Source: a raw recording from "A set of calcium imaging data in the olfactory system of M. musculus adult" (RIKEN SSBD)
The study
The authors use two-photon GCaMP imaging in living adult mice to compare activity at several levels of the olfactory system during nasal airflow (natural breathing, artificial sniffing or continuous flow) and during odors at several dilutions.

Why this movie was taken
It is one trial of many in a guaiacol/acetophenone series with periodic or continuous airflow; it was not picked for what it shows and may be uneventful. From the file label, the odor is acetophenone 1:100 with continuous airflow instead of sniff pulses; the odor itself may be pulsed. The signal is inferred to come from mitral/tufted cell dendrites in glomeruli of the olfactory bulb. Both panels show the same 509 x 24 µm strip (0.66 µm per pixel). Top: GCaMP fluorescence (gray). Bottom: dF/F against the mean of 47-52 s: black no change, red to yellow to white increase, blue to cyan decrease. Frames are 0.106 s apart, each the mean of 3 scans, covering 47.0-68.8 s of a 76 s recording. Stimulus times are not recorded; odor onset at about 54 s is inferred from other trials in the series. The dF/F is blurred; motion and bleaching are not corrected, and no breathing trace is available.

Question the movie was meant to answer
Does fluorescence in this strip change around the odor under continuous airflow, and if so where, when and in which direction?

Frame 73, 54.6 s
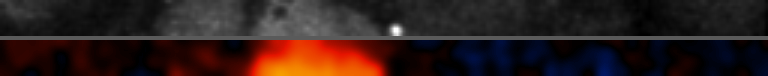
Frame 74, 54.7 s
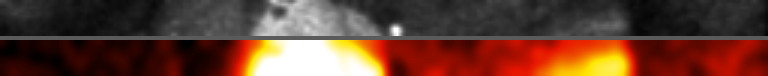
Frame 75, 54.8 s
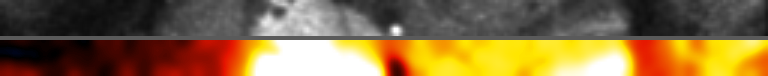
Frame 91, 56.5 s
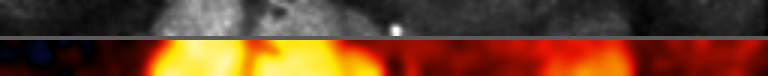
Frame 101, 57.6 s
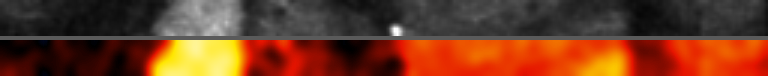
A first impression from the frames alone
The earliest and strongest odor responder inverts into deep suppression while its neighbours keep responding. Seen: this glomerulus responds first and saturates the dF/F scale at 54.7-55.0 s. Its peaks shrink with each pulse, it is mostly below rest in the troughs from 59.4 s, and it sits at about half its pre-odor fluorescence from about 61 to 64 s. It returns to about rest by 67.2 s. The decrease fills the same curved outline as the earlier increase. The first glomerulus and the far-side neuropil stay strongly active until the pulses end, so fading odor or bleaching does not explain it. Established: receptor-neuron adaptation, presynaptic inhibition of receptor axons, and periglomerular or short-axon inhibition can all lower mitral/tufted calcium. Inference: the receptor channel most sensitive to this odor may be driven into adaptation or depolarisation block. Less likely, strong activity acidifies the neuropil and quenches GCaMP.

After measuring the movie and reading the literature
First-responding smell glomerulus dims well below rest
In three of three acetophenone trials from one mouse field, the smell-center unit that reacts first fades while its neighbors keep pulsing, then stays far dimmer than its resting level for at least several seconds.

The cause cannot be tested with these movies: there is no receptor-axon signal, dilution series, blocker or solvent trial. What can be tested is the event, and it is real.

In 3 of 3 acetophenone trials one glomerulus rises first, by less than a frame over the next region. It is strongest only in absolute rise; G4 has the larger fractional peak. In movie 121 its pulse peaks fall from 3.2 to about 0 over ten odor pulses, while G3 and G4 keep about two-thirds or more of theirs. It then sits at -50% in the gray panel or -29% in the dF/F panel, depending on offset, and recovers by about 67 s. All 12 tiles of it drop in each acetophenone trial; none do at that time in three guaiacol trials. In guaiacol with periodic flow a smaller dip comes later. Focus, motion, clipping and contrast do not explain it.

Could processing make it? Averaging three scans, smoothing and the 47-52 s baseline cannot create a decrease confined to one glomerulus that appears in the raw-intensity panel; offset changes its size. The excerpt ends at 68.8 s, so recovery in 123 is unseen, and odor timing is inferred.

Two results point to loss of ongoing drive. The main part of the glomerulus reaches a similar brightness in three trials (2.6% spread) from baselines differing by 28%; the right part (8.8%) is less exact, and unsilenced G3 is similar (8.0%). In the one periodic acetophenone trial it stops following air pulses (0.310 to 0.002), in both panels, while three other regions keep 63 to 71%. Published work shows that resting glomerular calcium depends partly on airflow-driven input (PMC13116878).

Other results limit that reading. G4 loses its air response in 123 with its mean only 13% down, and after guaiacol this glomerulus loses most of its air response while above rest. So air-response loss and suppression are separable, and the former is not special to the first responder. GCaMP may also miss small inputs at low calcium. First-peak size does not predict air-response loss (rho -0.08).

I favour adaptation or silencing of receptor input (about 55%), with slow bulb inhibition a live rival (about 35%). The first reader's claim that this is the most sensitive channel is untested. The nearest paper opened, PMC8059884, already shows adapting and biphasic glomerular responses with reduced glutamate. What is left is loss of the clean-air response after odor, in one periodic trial per odor, one field, one animal at most; the probable source paper, unread, may show it.

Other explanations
1. Slow inhibition within the bulb (presynaptic GABA-B or dopamine D2 on axons, or self-inhibition), about 35%. FOR: can remove calcium and airflow locking; a published model and data attribute smaller high-concentration responses of sensitive M/T glomeruli to inhibition (PMC11908152). AGAINST: must outlast neighbours' odor activity by about 5 s or more. Not excluded by any test here.
2. Lateral inhibition from strongly driven neighbours, about 5%. AGAINST: in guaiacol trials G3 and L are driven as hard or harder without early suppression of G2; G1, driven strongly only by acetophenone, is near or below rest by about 62 s.
3. Depolarisation block of the dendrites, under 3%: calcium should stay high. Depolarisation block of receptor neurons is NOT excluded; it is one form of the peripheral explanation.
4. Acid quenching of GCaMP, about 3%: should scale the air-pulse response, not remove it.
5. Focus, motion, bleaching or display, under 2%.
These overlap in part; the remainder is unassigned.

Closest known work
NEAREST OPENED: PMC8059884, glutamate and calcium imaging on mitral/tufted dendrites. SAME: adapting responses, more adaptation at higher concentration, biphasic excitation/suppression in 3.5% (26/748) of glomerulus-odor pairs, suppressed calcium usually with reduced glutamate. DIFFERS: the passages read do not show loss of the response to clean air pulses after odor, or a similar floor from different baselines. That is what is left as possibly new, with 1 glomerulus.
PMC13116878 (opened): glomerular resting calcium depends partly on airflow-driven receptor spiking. DIFFERS: blocked by toxin or nostril plug, not by a preceding odor.
PMC4585128 (opened): habituation of M/T glomeruli after 30 s odor, peripheral. DIFFERS: later odor responses, minutes.
PMC7198493 (opened): OMP-null receptor neurons silenced by repeated odor or mechanical stimulation; OMP-retaining ones keep firing. DIFFERS: mutant, tissue recordings.
PMC11908152 (opened): non-monotonic M/T glomeruli, explained by inhibition; competing explanation.
PMC12236928 (opened): early glomeruli suppress later ones; the reverse case.
PMC7335155 (opened): antagonism in receptor neurons.
PMC7378796, PMC4672005 (opened): no match in passages read.
Lecoq et al. 2009, 'Peripheral adaptation codes for high odor concentration in glomeruli' (not opened; search 19 did not find it): probably close by title.

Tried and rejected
Focus, drift, bleaching. Noise (worst pre-odor 2-s mean -8%). Clipping or different display contrast: dark gap reads 0.008-0.009 in the three acetophenone movies and does not change, no zero pixels in G2. Compression of the gray panel as cause of lost airflow locking: rejected, same result in the dF/F panel. End of airflow: rejected, L and G1 still follow air pulses in 123. Carry-over between trials: resting level in 122 is no lower than in 121. 'Bigger first response, bigger airflow loss': not supported. 'Airflow loss is unique to the first responder' and 'silence at the floor explains airflow loss': both rejected by G4 in 123 and G2 in 128.

